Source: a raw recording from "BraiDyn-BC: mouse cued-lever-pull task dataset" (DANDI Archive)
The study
25 water-restricted, head-fixed mice were trained over 15 sessions to pull a lever with the right forelimb within 1 s of a tone and hold it for water. The collection links cortex-wide activity to movement and to behavioural change during learning; rest and sensory stimulation under anaesthesia were also recorded.

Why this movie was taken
It is one routine excerpt of many, not chosen for its content. Awake male VGluT1-Cre::Ai162 mouse, training day 12. GCaMP6s in excitatory neurons reports population calcium, not single cells, imaged through intact skull. Olfactory bulbs top, visual cortex bottom, left hemisphere left; possibly rotated or mirrored. Left panel: blue-excited fluorescence, fixed contrast. Right panel: blue minus violet dF/F against each pixel's 25th percentile in this clip, -4.7% (black) to +40.4% (white); some blood-flow signal remains on vessels. Each frame averages 9 raw frames (about 0.3 s); 0-59.4 s, no spatial scale. Tones before successful pulls: 3.9, 18.4 s; water: 4.5, 18.9 s. Longer pulling bouts: 4.4-6.2, 11.8-12.8, 18.9-20.3 s; brief pulls throughout. Licks: 4.2-5.7, 12.0-12.6, 19.1-20.0, 54.7-55.3 s. Body movement (2 s means) at least twice session average: 4-6, 12-14, 20-22, 54-56 s.

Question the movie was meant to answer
Where and when does dorsal cortical activity change, if at all, around tones, pulls, licks, water and body movement?

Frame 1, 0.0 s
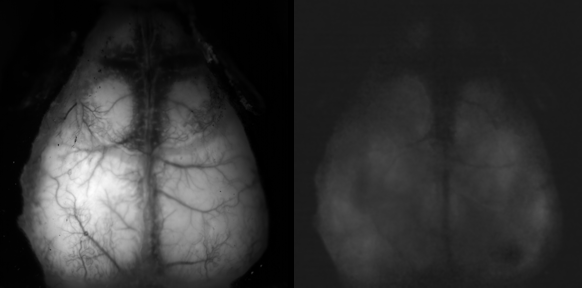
The excitatory neurons of the mouse's dorsal cortex are in a quiet but not silent state, about 4 s before the first successful trial's tone. When these VGluT1-lineage cells fire, calcium enters through voltage-gated channels and synaptic receptors and binds GCaMP6s, which brightens and then fades over roughly a second, so each patch reports the pooled, slowed activity of many cell bodies and much neuropil. The raw fluorescence shows both hemispheres, divided by the midline sinus and crossed by vessels whose haemoglobin absorbs light; its uneven brightness reflects expression and optics as well as calcium, so dF/F is the better guide to activity.

In other work, frontal motor areas drive forelimb and tongue movements, more lateral and central somatosensory areas receive touch and limb feedback, and retrosplenial and visual areas lie behind. A trained pull with the right forelimb should particularly engage left sensorimotor cortex, although licking and whole-body arousal can recruit both sides.

Here dF/F sits only slightly above each pixel's low reference, with faint, roughly bilateral elevation in lateral posterior cortex and central sensorimotor regions. This is probably ongoing spontaneous activity or residue from earlier behaviour. The small dark posterior patch in the right hemisphere may be vascular, so I would not call it neuronal suppression.

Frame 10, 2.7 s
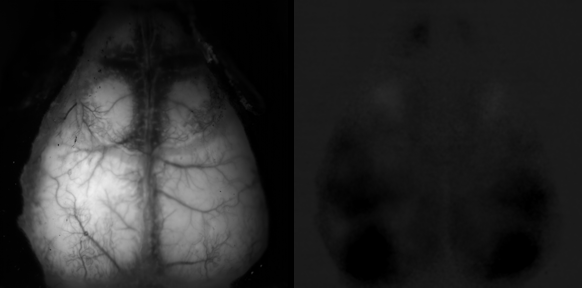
The cortex passes through an abrupt posterior burst and then a lull, all before the first successful trial's tone and with no licking or lever pull recorded. A left visual-area patch stays raised at about 0.6-1.2 s while its right counterpart dips. At 1.5 s both visual areas jump together, the left to about 20% and the right to about 11%, while central somatosensory cortex stays at only a few percent. Frontal, probably motor, cortex follows at 1.8 s as visual cortex is already fading. Both visual areas then empty from their centres outward, and by 2.7 s visual and lateral somatosensory areas are below reference on both sides, with small frontal patches slightly raised.

So steep and paired a rise suggests many excitatory cells recruited by a shared drive, and the fall fits them ceasing to fire together. Body movement averages only a fifth of its session mean over these 2 s, so a spontaneous event of quiet wakefulness is likelier than a movement, though a visual input is possible. The right posterior dip I called possibly vascular has grown area-shaped, and that area then fires strongly, so reduced neuronal activity now seems likelier, though incompletely corrected blood flow could deepen it.

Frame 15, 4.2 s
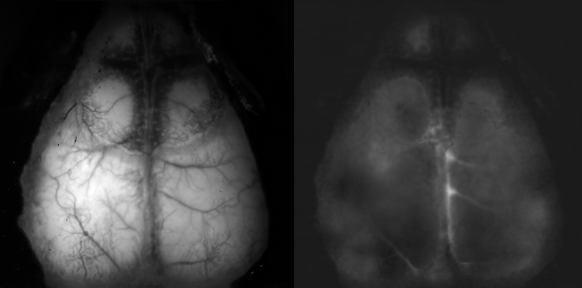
The cortex leaves its lull before the tone, then becomes broadly active as licking begins. At 3.0 s, frontal, probably motor, patches strengthen on both sides. By 3.6 s, activity appears in left central somatosensory cortex, right medial motor cortex and both posterior lateral areas, while the left olfactory bulb reverses its dip, perhaps with sniffing. Because these rises precede the 3.9 s tone, they are not tone-evoked; and because no lever pull is recorded until 4.4 s, spontaneous arousal or preparatory movement is likelier.

The pattern changes little at 3.9 s, so no distinct tone response stands out. By 4.2 s both hemispheres rise together, the left central focus persisting, consistent with licking, growing body movement and preparation for the longer pull at 4.4 s. The sharpest new signal traces the midline sinus and its tributaries. The registered brain stays in place, so this is probably a fall in the sinus's blood volume, which lets more fluorescence through, rather than neuronal firing, and it may also inflate part of the broad rise.

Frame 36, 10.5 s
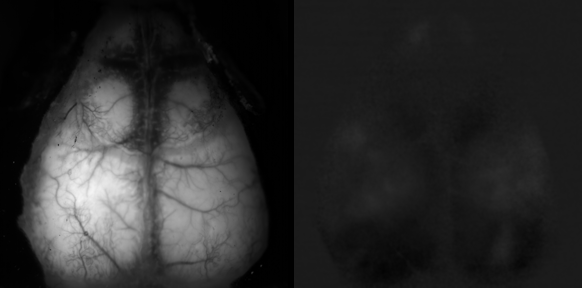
During the pull, licking and water delivery, excitatory populations in both hemispheres become strongly active. By 5.4 s, central sensorimotor cortex leads on both sides at about 21%, while a left lateral somatosensory patch and medial posterior cortex lag. This near-symmetry argues against a response only to the right forelimb; licking, posture and arousal probably contribute, and their overlap hides any separate water response.

The midline-sinus signal holds until about 6.0 s and falls as the pull ends at 6.2 s, while central cortex stays raised, so the artefact I suspected cannot explain most of the cortical rise. Frontal areas decline earlier, yet at 7.2 s, about 1 s after the long pull, a band along the posterior edge of somatosensory cortex has strengthened, more clearly on the left. No lever pull is recorded then, but body movement is still well above average, so limb or body feedback may keep these cells firing beyond slow GCaMP6s decay.

Activity then drops steeply by 8.4 s, apart from a small sensorimotor rise at about 9.0-9.3 s after a brief pull at 8.9 s. By 10.5 s, posterior visual areas are below reference except for a narrow right patch, resembling the lull at 2.7 s.

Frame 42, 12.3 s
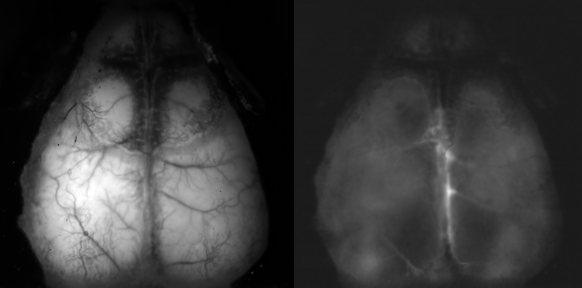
Excitatory populations across both hemispheres switch from the lull to broad activity within about 0.6 s as the mouse starts its second long pull (11.8 s) and licks (from 12.0 s). Until 11.4 s, central sensorimotor activity is still fading and posterior lateral areas stay low, with only faint, roughly paired elevations in medial posterior cortex. Central and lateral sensorimotor areas begin rising at 11.7 s, and frontal cortex and olfactory bulbs clearly join by 12.0 s.

No water is recorded here, so reward delivery is not needed for this widespread response. Pulling, licking, posture and arousal probably combine to drive it, and near-symmetry again argues against right-forelimb control alone. The rise is uneven: a left posterior lateral, probably visual, patch strengthens, while medial posterior cortex and a small left frontal spot lag.

The midline sinus and its tributaries brighten again at movement onset, supporting a venous blood-volume change with pull-and-lick effort that may inflate nearby signal.

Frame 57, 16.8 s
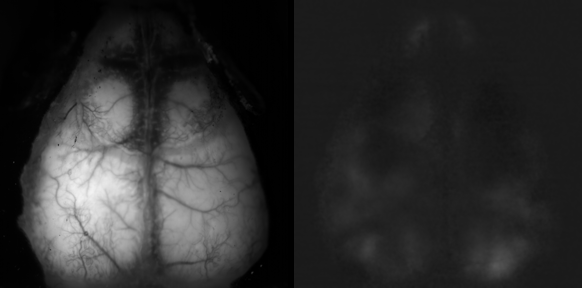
Excitatory activity outlasts the second pull and licking, then retreats from front to back as body movement subsides. Central sensorimotor cortex peaks at 12-13% on both sides at about 12.6-12.9 s, as pulling (to 12.8 s) and licking (to 12.6 s) end. It then holds near that level to 13.5 s while the midline sinus signal falls to a third, so the sinus artefact cannot explain the sustained activity. Continued body movement and slow GCaMP6s decay probably both contribute.

Frontal areas then decline, but a band along the posterior edge of somatosensory cortex grows from 13.2 s and stands out on both sides at 14.1-14.4 s. A similar band followed the first long pull; its return without water argues against a need for reward and favours body or whisker feedback, or a post-movement state. It begins before a brief pull at 14.0 s, which may help sustain it.

By 16.8 s frontal and central areas are at or below reference and the olfactory bulbs have dimmed, while posterior lateral, probably visual, patches persist, most strongly on the right. Unlike the 10.5 s lull, this quiet spares visual cortex, perhaps reflecting spontaneous activity.

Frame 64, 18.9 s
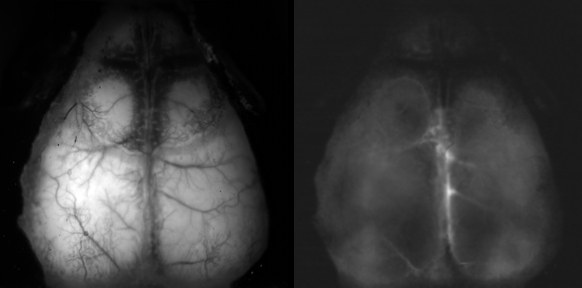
The sensorimotor cortex stays quiet until the tone at 18.4 s, then excitatory populations in both hemispheres switch on together as the second successful trial begins. Until 18.3 s only the paired posterior, probably visual, patches and a faint right lateral somatosensory patch persist, while the olfactory bulbs fade. By 18.6 s frontal and lateral cortex rise on both sides, and by 18.9 s lateral and central sensorimotor areas are stronger.

Unlike in the first trial, this broad rise follows the tone and precedes recorded licking. Water and the long pull begin only around 18.9 s, and no shorter pull is recorded after 14.0 s, so none of these can have started it. The tone, preparation and early movement that does not yet pull the lever remain hard to separate, especially as the midline sinus brightens at the same time, suggesting the body was already moving or tensing. That vascular signal may inflate nearby cortex. Near-symmetry and lagging medial posterior cortex resemble the rewardless 12 s bout, favouring a general movement-and-arousal response over a purely auditory one.

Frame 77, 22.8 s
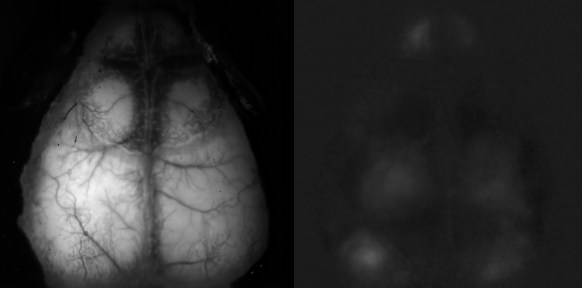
The excitatory populations reach their trial peak during pulling, licking and water delivery, then quieten from front to back, as after the second pull. By 19.5 s central sensorimotor and frontal cortex are strongly active on both sides, while medial posterior cortex and a left lateral somatosensory patch lag, as in the first trial. The overlap again hides any separate water response.

Pulling ends at 20.3 s and licking at 20.0 s; the midline sinus signal halves by 20.4 s and has collapsed by 21.0 s, when frontal areas have dimmed. Central somatosensory cortex stays raised to about 21.6 s, probably combining limb or body feedback with GCaMP6s decay while body movement continues. The sinus signal therefore seems tied more to pull-and-lick effort than to general movement, though 2 s averages are coarse.

By 22.8 s central cortex is nearly quiet, but a left posterior, probably visual, patch rises between 21.0 and 21.9 s and then holds at 8-9% while its surroundings fade. That suggests new local firing, spontaneous or visually driven. The olfactory bulbs, especially the left, also outlast frontal activity, perhaps reflecting sniffing.

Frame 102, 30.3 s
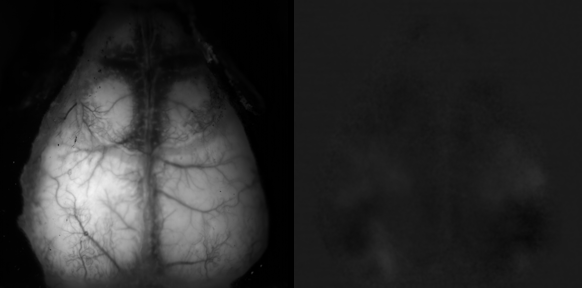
Excitatory populations in both hemispheres produce two modest, widespread surges, each beside a brief lever pull (23.7 s and 27.3-27.5 s) and without a recorded tone, lick or water delivery. From 23.1 s activity builds to a peak at 23.7-24.0 s across frontal, lateral and central sensorimotor areas, strongest in the left central focus that was still slightly raised at 22.8 s, while medial posterior cortex stays low. The rise starts before the pull, so preparation or other movement probably contributes. The surge has largely gone by 25.2 s. A weaker one peaks at about 27.9 s, just after the second brief pull, favours lateral cortex, especially on the left, and has gone by 29.1 s.

The midline sinus stays faint through both surges, so the vascular artefact probably contributes little, and it seems to need the effort of a longer pull with licking. The olfactory bulbs fade by 26.4 s, then brighten with the second surge, perhaps with sniffing.

The left visual patch weakens by 24.0 s, consistent with transient local firing. By 30.3 s the cortex resembles the 10.5 s lull: posterior lateral areas are below reference on both sides, sparing a narrow left posterior strip, while right lateral somatosensory cortex stays faintly raised.

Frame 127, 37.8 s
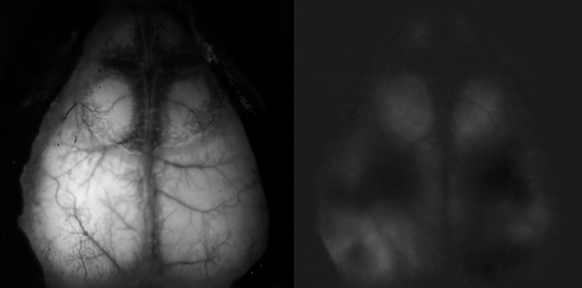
The excitatory populations now shift activity between cortical networks without a recorded tone, lick, water delivery or long pull. A modest bilateral sensorimotor surge at 31.5 s, joined by the olfactory bulbs, follows a brief pull at 30.9-31.4 s and has collapsed by 32.7 s, leaving lateral somatosensory areas below reference. From 33.9 s the posterior lateral, probably visual, areas become strongly active, reaching about 17% on the right but 9% on the left at 34.2 s, while central somatosensory cortex stays low. Frontal, probably motor, cortex peaks about 0.3 s later, most on the left. No pull is recorded then, so this repeats the 1.5 s burst, frontal delay included.

The posterior burst has largely gone by 34.8 s. A brief pull at 35.1 s is followed by a weak surge, in which activity surrounds a dimmer core in both visual areas, as again at 36.6 s. In other work, higher visual areas border primary visual cortex (PMC5218535), so core and rim may be separate visual populations. By 37.8 s, around another brief pull, frontal cortex strengthens on both sides and the left rim persists, while central somatosensory areas dip below reference.

The midline sinus remains dark, so the movement-linked artefact cannot explain these rises. The posterior burst is probably spontaneous or arousal-linked, though visual input remains possible, and residual blood flow may deepen the dips.

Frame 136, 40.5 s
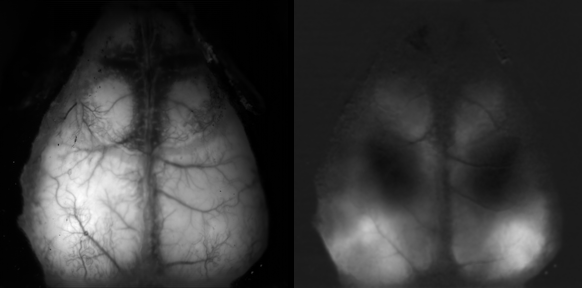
The excitatory populations in posterior, probably visual, cortex fire in a strong, abrupt bilateral burst at 40.5 s, with no tone, lick, water delivery or lever pull recorded at that moment. A weak, widespread surge at 38.1-38.4 s comes first, just after a brief pull at 37.9 s. As it fades, the olfactory bulbs and a right medial motor patch peak by about 39.0 s, perhaps with sniffing, while central somatosensory cortex sinks below reference on both sides.

The left visual core, dim inside its rim at 37.8 s, is below reference from 39.3 to 40.2 s while its right counterpart is already rising again. About 0.3 s later both are bright, at about 20% on the left and 28% on the right, so the core's dip was a reversible state. Such a steep, paired rise suggests many cells recruited by a shared drive. Body movement around the burst is only a tenth of the session average, which favours a synchronous event of quiet wakefulness, though visual input remains possible.

Frontal patches stay raised and central somatosensory cortex stays low, repeating the 34.2 s pattern more strongly. The dark midline sinus argues against the movement-linked artefact, though blood flow may still shape the central dips.

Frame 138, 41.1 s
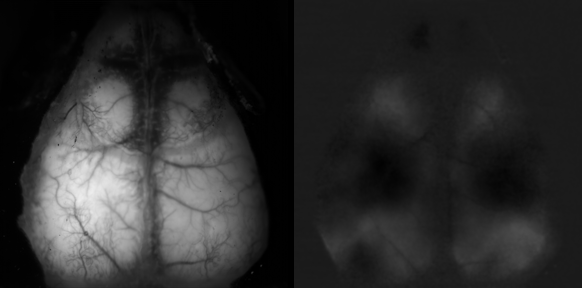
The excitatory populations end the posterior burst almost as abruptly as they began it. Both visual areas dim sharply by 40.8 s and are only modestly raised by 41.1 s, so synchronous firing probably stopped within about 0.3 s of the peak, leaving GCaMP6s to release its calcium. The left visual core falls furthest, to about reference inside a still faintly raised rim, while its right counterpart stays slightly elevated. The core-and-rim pattern of 36.6 s thus returns, supporting separate visual populations that the burst briefly joined.

Frontal, probably motor, cortex behaves differently: an anterior lateral focus, clearest on the left, brightens at 40.8 s as visual cortex fades, then weakens. Frontal cortex also peaked late at 1.8 and 34.5 s, so activity may pass forward from visual cortex or frontal cells may be recruited later. A movement is less likely: no lick, tone or lever pull accompanies it, and body movement is only a tenth of average.

Central somatosensory dips deepen and spread on both sides. Reduced firing is likely, though a delayed blood-volume rise after the burst could exaggerate these dips and hasten the apparent visual decline.

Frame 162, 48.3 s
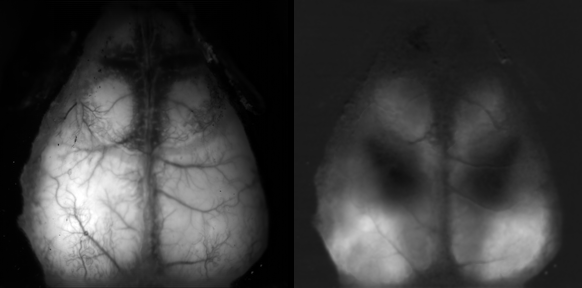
The excitatory populations swing from widespread quiet into another strong posterior burst, with no recorded tone, lick, water delivery or long pull. The visual rim fades by 42.3 s, and lateral and central somatosensory cortex falls below reference by 43.5 s, mainly on the left. A modest bilateral surge peaks at 44.4 s, around a brief pull at 44.3 s, and includes frontal and posterior lateral cortex, medial strips that are probably retrosplenial, and the olfactory bulbs. A brief pull at 46.0 s brings only a small rise. By 47.1 s both somatosensory and visual areas are deeply low, while small frontal patches stay near reference.

Within 1.2 s, both visual areas become strongly active, at about 25%, frontal cortex rises and central somatosensory cortex stays comparatively low. Raw fluorescence brightens in both visual areas too, supporting a calcium rise. No pull is recorded within 2 s before it, and body movement is half the average or less. This posterior-frontal burst, after 1.5, 34.2 and 40.5 s, suggests a recurring network state of quiet wakefulness, perhaps drowsiness or fluctuating arousal; visual input remains possible. The left core now joins its rim. Blood flow after the 44.4 s surge may deepen the trough, but reduced firing is likely.

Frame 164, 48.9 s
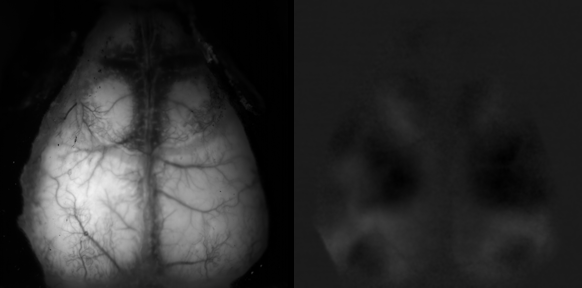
The excitatory populations end this fourth posterior burst within about 0.6 s. Both visual areas lose much of their signal by 48.6 s, and by 48.9 s only faint rims remain raised. Raw fluorescence also dims over both visual areas, supporting a real calcium fall. The fall is steep for slow GCaMP6s, so an abrupt stop in synchronous firing is likely, with a delayed blood-volume rise possibly hastening it.

The left visual core again falls furthest, dipping below reference, and a dim right core shows inside its own rim. After the 40.5 s burst the right core stayed slightly raised, but both cores were also dim after the 1.5 s burst and at 35.4 s, so this pairing strengthens the case for distinct core and rim populations on both sides.

Frontal cortex fades alongside visual cortex, leaving weak strips, clearest on the left. No late frontal peak follows, so the stagger seen at 1.8, 34.5 and 40.8 s is frequent but not a fixed part of these bursts. Somatosensory dips spread, especially laterally on the right, probably combining reduced firing with residual blood flow.

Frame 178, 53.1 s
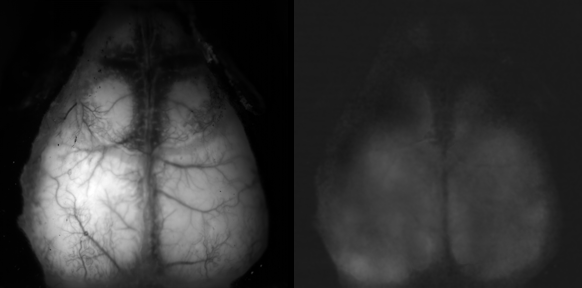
The excitatory populations pass from a brief movement-linked activation, through a visual trough, into a broad bilateral surge as the mouse pulls the lever again. At 49.5 s, frontal and lateral cortex rise modestly on both sides with a brief pull (49.5-49.6 s), as the midline sinus and its tributaries brighten sharply, probably through a blood-volume change. By 49.8-50.1 s, when the sinus has faded, central somatosensory cortex and the posterior somatosensory edge are higher still, so the artefact cannot explain this response. No lick is recorded, so licking is not needed for the sinus signal, though most other brief pulls left it dark.

The left visual core lags its rim, rising only briefly, and by 51.0 s both visual areas are below reference. By 52.5 s central somatosensory areas and a left posterior visual patch recover. Within 0.6 s, somatosensory, visual and medial posterior, probably retrosplenial, cortex rise together, while anterior lateral cortex and the olfactory bulbs lag. A lever pull is recorded from 52.9 s, so movement probably contributes. The sinus stays dark against its surroundings. Medial posterior cortex lagged in the earlier long pulls, so this surge recruits a different network, perhaps with added arousal or visual drive.

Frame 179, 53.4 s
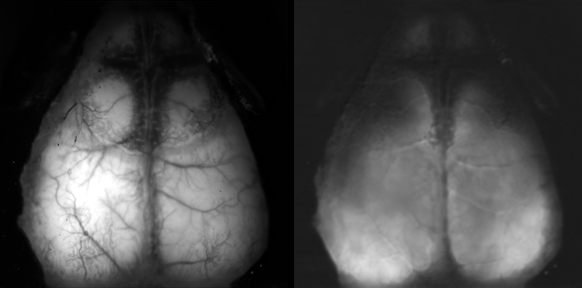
The excitatory populations turn the broad surge into a strong posterior-led burst within about 0.3 s, during a brief lever pull (52.9-53.5 s) but still more than 1 s before the licking at 54.7 s. Both visual and posterior lateral areas jump highest, to about 30%, while central somatosensory, medial posterior (probably retrosplenial) and medial motor cortex rise to about 16-20% on both sides. Anterior lateral cortex, especially on the left, still lags, but the olfactory bulbs now join, perhaps with sniffing.

Such a steep, paired rise suggests a shared drive, probably arousal or visual input added to movement. Unlike the bursts at 1.5, 34.2, 40.5 and 48.3 s, this one comes with a pull and includes central somatosensory cortex, so it may combine the recurring posterior state with movement-linked activation. It is also far larger than the response to other brief pulls, so the pull alone is unlikely to explain it.

The midline sinus stays relatively dark, but thin bright and dark edges appear along its tributaries. The brain itself has not shifted, so vessels may have changed calibre as the mouse moved; this would not readily explain the broad visual rise.

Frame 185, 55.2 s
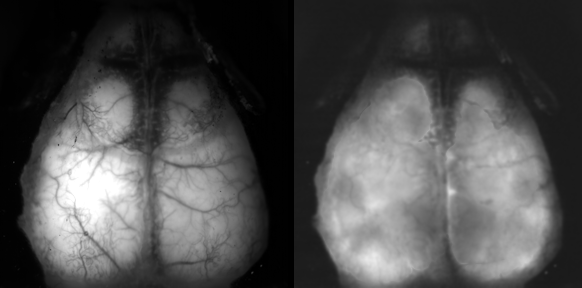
The excitatory populations hand over from a sustained posterior burst to a hemisphere-wide state as the mouse licks and pulls. Both visual areas peak near 54.0 s at about 40%, the strongest response of the minute so far, and stay strongly active through 54.6 s, longer than the earlier bursts. That suggests continued drive rather than one synchronous volley. Anterior lateral and left lateral somatosensory cortex remain comparatively low until then.

By 54.9 s, just after licking begins at 54.7 s and as a half-second lever pull starts, frontal and lateral sensorimotor areas switch on together on both sides, strengthening further by 55.2 s. Visual cortex falls meanwhile, and medial posterior, probably retrosplenial, cortex stays below its earlier peak. A left lateral somatosensory patch and a left medial frontal spot lag, as in the earlier pulling bouts. With no tone or water recorded, licking, pulling and body movement appear sufficient for this pattern, but they overlap too closely to be separated.

The olfactory bulbs dim after 54.6 s, so sniffing may have changed. Vessel junctions beside the sinus brighten with licking and pulling, probably a blood-volume effect, too local to explain the cortical rise.

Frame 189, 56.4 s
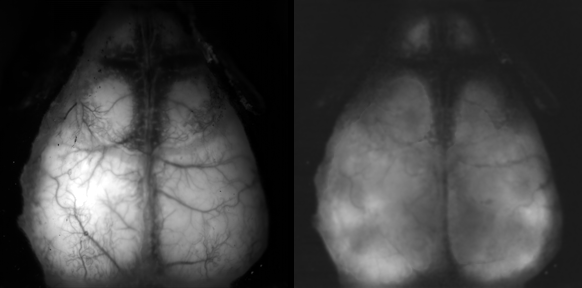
The excitatory populations wind down after licking (to 55.3 s) and a brief lever pull (to 55.4 s) end, with frontal and central areas retreating ahead of posterior lateral cortex. Sensorimotor cortex is still high at 55.5 s on both sides, then fades steadily, central areas falling from about 26-30% to 15-19% by 56.4 s. This slower decline, unlike the abrupt ends of the earlier posterior bursts, fits GCaMP6s decay plus some firing tied to body movement, which stays high until about 56 s.

Patches along the posterior edge of somatosensory cortex and the most posterior visual rim hold their signal best on both sides, while the left visual core stays dimmer. A similar edge band followed the first two long pulls; its return after a bout that also included a pull fits body and whisker feedback or a post-movement state, but cannot exclude a link to lever pulling. In other work, the rostrolateral area near this border handles both touch from whiskers and vision (PMC12436497), so it is one candidate source.

The bright vessel junctions beside the sinus fade by 55.8 s, well before cortex, supporting a separate blood-volume origin. The olfactory bulbs brighten as frontal cortex falls, perhaps with renewed sniffing.

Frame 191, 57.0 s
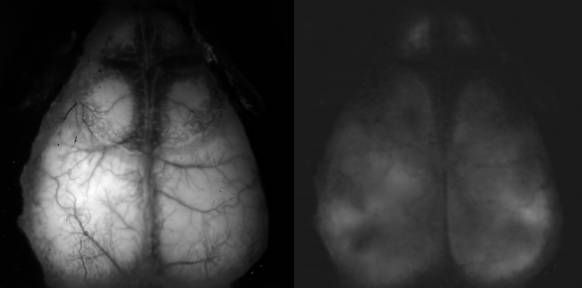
The excitatory populations continue to quieten after licking, pulling and body movement, but areas let go at different rates. Between 56.4 and 57.0 s most of both hemispheres falls steadily, and frontal cortex drops to only just above reference, consistent with little new firing while GCaMP6s releases its calcium.

Three places outlast the rest: the lateral patches along the posterior edge of somatosensory cortex on both sides, a left central somatosensory focus that now stands out because its surroundings fade faster, and the right posterior visual rim. The left visual rim, as strong or stronger at 56.4 s, loses about two thirds of its signal by 57.0 s, while the right rim loses nearer half, so the two visual areas are slightly mismatched. The left core falls to about 4%, again separating from its neighbours.

With the same indicator throughout, this unevenness suggests some local firing continues, perhaps from body or whisker feedback, though starting level and residual blood flow also matter. The olfactory bulbs, especially the left, fade more slowly than frontal cortex, perhaps with continued sniffing.

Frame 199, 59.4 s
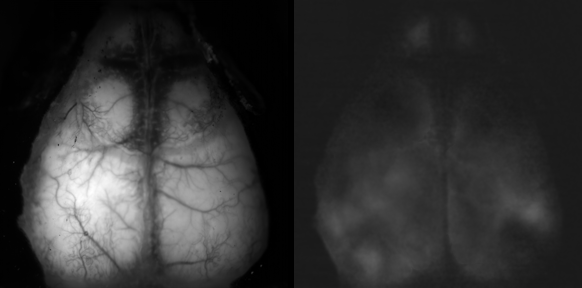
The excitatory populations finish settling after the licking and pulling bout, then produce a modest, widespread surge around a brief lever pull at 58.5 s, with no recorded tone, lick or water delivery. Most of both hemispheres falls close to reference by 57.9 s, and by 58.2 s the left visual core sinks below it while the right reaches about reference. Reduced firing is likely, though a delayed blood-volume rise after the bout could deepen these dips. The left posterior visual rim holds level at 57.3 s while the right keeps falling, so the left-right mismatch I noted at 57.0 s was only transient.

The right lateral patch along the posterior somatosensory edge stays active throughout and rises again to about 15% with the surge, too long for GCaMP6s decay alone, so local firing probably continues there.

By 58.8 s central and lateral somatosensory, medial posterior and medial frontal cortex have risen on both sides, while left anterior lateral frontal cortex lags. The left visual area recovers and keeps a bright patch at 59.4 s as the surge wanes; the right core stays dim. The midline sinus stays dark against its surroundings, so the artefact explains little; the pull or the movement and arousal around it probably drive the surge.

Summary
The dorsal cortex's excitatory neurons admit calcium when they fire. GCaMP6s pools and slows that signal over many cells, while residual blood flow shapes it near vessels.

Over the minute, the cortex alternated between two broad patterns with quieter lulls (2.7, 10.5, 30.3 s). In the first, frontal and central-lateral sensorimotor areas of both hemispheres rose around pulling and licking (4.2-7.2, 11.7-13.5, 18.6-21.6, 54.9-56.4 s). Medial posterior cortex lagged in the long pulls, and frontal areas faded before posterior ones. In the second, probable visual cortex burst on both sides while central somatosensory cortex stayed low (1.5, 34.2, 40.5, 48.3 s), with no lick, tone, water delivery or lever pull recorded at those moments. Frontal cortex joined, often about 0.3 s late. The 40.5 and 48.3 s bursts ended within about 0.6 s.

A broader posterior burst at 53.1-54.6 s, the strongest in visual cortex (about 40%), began with a brief pull, included central somatosensory cortex and gave way to the lick-and-pull pattern. Smaller surges filled the gaps, several beside brief pulls (23.7, 27.3, 30.9, 44.3, 49.5, 58.5 s).

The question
This movie answers the question partly. It clearly shows widespread, nearly symmetric sensorimotor activation around pulls and licks (5.4, 12.0-13.2, 18.9-19.5, 55.2 s). Central sensorimotor signal followed body movement across the minute (correlation 0.83 over 2 s bins). Activity outlasting pulls and licks at 13.2 and 21.0 s accompanied body movement, with indicator decay probably contributing.

The second bout needed no recorded water. The 55.2 s pattern needed no tone or water, but combined licking with a half-second pull. No distinct tone response appeared at 3.9 s; the rise at 18.6 s followed the tone, but preparation or early movement could explain it. Water overlapped licking and pulling, so its effect cannot be separated. Two successful trials and 2 s movement averages limit attribution. Strong posterior bursts (1.5, 40.5, 48.3 s) show that large changes also occur outside the listed events, when body movement was half the session average or less.

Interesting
1. Posterior bursts recurred while central somatosensory cortex stayed low. Rest recordings of this mouse, without tones or water, contain similar bursts, so the task is not required. They could mark quiet wakefulness, fluctuating arousal or visual input. Some GCaMP6 mouse lines also produce abnormal epileptiform events, usually further forward (PMC5604087), and imaging alone cannot exclude these. I am confident of the pattern, unsure of the cause; blood flow may deepen the dips. Pupil and face video, darkness and electrophysiology could test this.

2. Each visual area seemed to contain a core that behaved differently from its rim: cores fell before rims after bursts (2.1, 48.9 s on both sides, 41.1 s on the left) and were dim inside active rims at 35.4 s. This could separate primary from higher visual areas. I am moderately confident; retinotopic mapping aligned to these images would test it.

3. Activity along the posterior somatosensory edge outlasted the first two long pulls (7.2, 14.4 s) and the lick-and-pull bout (56.4 s), persisting on the right to 59.4 s. It could reflect body or whisker feedback, a post-movement state, or the nearby rostrolateral area, which handles touch and vision (PMC12436497). I am moderately confident of the pattern, less of its cause. Whisker tracking, whisker trimming and sensory maps would help; averaging many bouts would show whether it recurs.

